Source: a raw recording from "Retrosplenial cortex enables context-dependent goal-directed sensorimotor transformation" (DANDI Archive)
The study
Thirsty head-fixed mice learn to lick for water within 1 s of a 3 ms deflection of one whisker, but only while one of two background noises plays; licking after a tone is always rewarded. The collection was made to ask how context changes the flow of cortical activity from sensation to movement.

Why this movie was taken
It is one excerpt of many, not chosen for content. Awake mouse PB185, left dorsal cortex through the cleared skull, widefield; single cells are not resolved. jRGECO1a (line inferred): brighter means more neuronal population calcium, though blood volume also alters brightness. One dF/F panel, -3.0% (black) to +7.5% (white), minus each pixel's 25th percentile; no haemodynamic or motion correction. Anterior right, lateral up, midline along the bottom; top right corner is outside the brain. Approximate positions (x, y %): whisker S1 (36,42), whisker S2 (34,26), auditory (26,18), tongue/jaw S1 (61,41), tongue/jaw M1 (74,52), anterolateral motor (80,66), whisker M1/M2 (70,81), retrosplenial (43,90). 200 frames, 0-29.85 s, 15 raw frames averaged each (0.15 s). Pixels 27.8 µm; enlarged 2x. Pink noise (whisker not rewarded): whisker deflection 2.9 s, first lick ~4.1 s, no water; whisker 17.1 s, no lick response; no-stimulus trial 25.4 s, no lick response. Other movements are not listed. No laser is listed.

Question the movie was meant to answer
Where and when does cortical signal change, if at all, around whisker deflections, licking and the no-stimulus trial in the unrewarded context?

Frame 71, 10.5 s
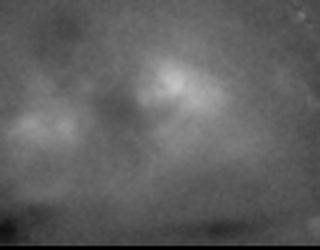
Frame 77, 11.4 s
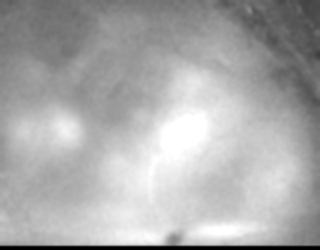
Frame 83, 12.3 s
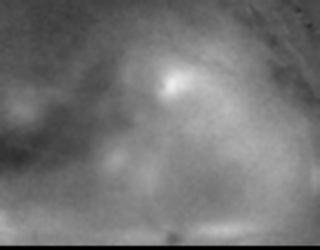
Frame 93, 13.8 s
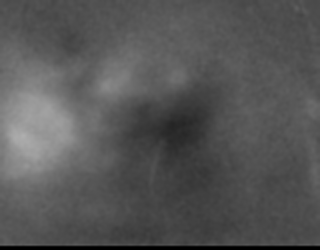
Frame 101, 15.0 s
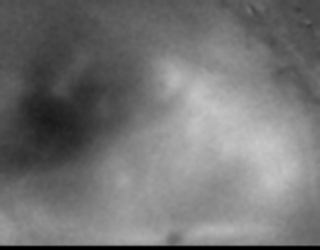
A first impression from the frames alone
One compact cortical patch switches between active island and silent hole. Seen: almost the same patch is a bright island at 14.4 s (inside a deep trough), 24.6 s and 29.7-29.85 s, and lies in or beside the saturated surge at 8.4 s. Near-coincident dark holes appear at 9.0-9.3, 16.2, 25.5 and 26.9 s. The notes list its surges but not that its silences have a similar size and place. Inference: a discrete module, perhaps a face/whisker representation, may enter up- and down-states as a unit, partly independent of its neighbours. The 14.4 s island is the strongest case, because it stays raised while surrounding sensorimotor cortex is low. Alternatives are a fixed vascular territory, or self-generated whisking followed by delayed blood absorption.

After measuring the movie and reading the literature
Touch-cortex patch brightens and dims with motor partner
In awake mice, brightness at a spot about 1 mm wide in the face-touch cortex rose and fell together with a matching spot in frontal motor cortex in 5 of 5 calcium movies, and the bright and dark spots in the movie first examined looked graded rather than like a switch between 'on' and 'silent'.

The tests that would settle cause could not be run: no facial video, reflectance or electrodes, and only 30 s of this session. The specific claim, one footprint for bright and dark events, stood out in 1 of 5 calcium movies; the two-state claim found support in none of 5 distribution tests.

What is seen: a patch of sensory cortex between whisker and tongue/jaw S1 is a bright island at 14.4-14.55, 24.6 and 29.55-29.85 s, with centres within about 0.4 mm and diameters of 1.0-1.5 mm. At 14.4 s it is at +1.2% while its annulus is at -0.6%. Of the first reader's hole times only 9.0 s overlaps most islands well; others are displaced or faint, although unnamed holes at 9.9, 25.05 and 27.0 s fit. The eight strongest rises and dips overlap by 0.49, above 577 other sites (median 0.25) and above 52 sites of similar hole depth. But the first half of the clip alone ranks only 0.92, and no other calcium movie passes the 95th percentile.

'Silent' is too strong. At 9.0 s the patch is at its 31st percentile and at 9.15 s at its 89th; other holes are truly low. The surround explains 85% of its variance. No calcium movie shows two modes. A two-Gaussian fit favours two components in the relative trace, which skew can explain, and 0.15 s averaging could hide brief states.

The more dependable result is the partner. In 5 of 5 calcium movies from three mice, patch contrast tracks a compact frontal spot (r 0.58-0.72), also after frame differencing (0.51-0.73). Moving the seed forward moves the partner laterally in strict order in all five by differences. The tdTomato movie correlates as strongly, but diffusely: spot minus ring is 0.13 against 0.65-0.82, without ordered topography. That is one control mouse.

Blood: five of seven troughs follow a peak within 1.65 s, but 53% of frames do, and other movies show no clear excess. Fast changes and an eightfold smaller tdTomato fluctuation argue against blood as main cause; a minor share remains possible. The filter can set apparent size and make relative holes, and excerpting could explain the exceptional footprint; the islands themselves are visible unfiltered.

Barrel-motor co-activation in spontaneous imaging is known (PMC4909937; PMC5328594), and the source paper averages similar correlations. I infer, at about 80%, graded activity of the known S1-M1 map. Face identity and any movement trigger remain untested.

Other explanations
1. Discrete module switching between two states as a unit: about 6%. For: matched footprint in 1 of 5 calcium movies, mixture fit dBIC 31. Against: no bimodality in 5 of 5, footprint not site-specific in 4 of 5, surround R2 0.85. The test has weak power for brief or overlapping states: 200 frames, each a 0.15 s average.
2. Blood absorption after bright events as main cause of holes: about 11%. The needed test, simultaneous reflectance, cannot be run. For: 5 of 7 troughs follow a peak by 0.45-1.65 s (2 of 7 by 0.45 s), a range compatible with blood delays. Against: chance is 53% of frames, and the other calcium movies give 7/15 (chance 0.46), 3/8 (0.67), 3/14 (0.21), 4/10 (0.56), so no clear excess; changes complete in 0.15-0.3 s; tdTomato relative SD is 0.09% against 0.76%. The small negative autocorrelation (about -0.1 at 1.35-1.65 s) permits a minor contribution.
3. Fixed vessel or brain motion: about 3%. No compact tdTomato patch; no motion registration was done.
4. Filter centre/surround effect or chance selection in a 30 s excerpt: does not make the islands, visible unfiltered, but can set their size, produce relative holes (9.15 s), and could explain the exceptional footprint, since first half and other movies do not reach the 95th percentile.

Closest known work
Nearest opened: PMC4909937 (awake GCaMP6 mice): barrel-cortex seeds correlate with motor cortex, 'islands of remote co-activation', and GFP mice show little connectivity for barrel seeds. Same S1-M1 coupling; no opposite-sign local events. What is left as new: only single-movie islands and dips in one footprint, which did not replicate as site-specific.
PMC13313688 (opened): same data; averaged spontaneous correlations between large ROIs.
PMC5328594 (opened): spontaneous maps triggered on barrel neurons show barrel plus motor cortex; consensus seed-pixel networks reflect axonal projections. Not local dips.
PMC9722264 (opened): bimodal slow-wave against persistent activity; its bimodal examples read were under anaesthesia.
PMC11177117 (opened): jRGECO1a with haemoglobin imaging, relevant to the blood rival.
PMC6608481 (Vanni & Murphy 2014; could not be opened, title seen in a reference list): reciprocal connections in somatomotor cortex from spontaneous GCaMP3 activity; a lead only.
PMC12632314, PMC4686423 (abstracts only): induced local ON/OFF periods or slow waves, not spontaneous patches.

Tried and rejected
Two-state amplitude: no bimodality in 5 of 5, mixture fit against; weak power. Hole as delayed sequel of a bright event: 5 of 7 against 53% chance, no clear excess. One outline for every named event: rejected for 8.4, 9.3, 16.2 and 27.15 s. Footprint replication: 0 of 4 movies, first half rank 0.92. Lowest/highest-10% frontal co-variation as neural proof: dropped, tdTomato passes. Task locking: patch peak at 2.7 s beside the first whisker time (script truncates times to frames), none at 17.1 s; one trial of each kind, inconclusive. Not run or not possible: facial video, reflectance, whole-session traces, 100 Hz frames.

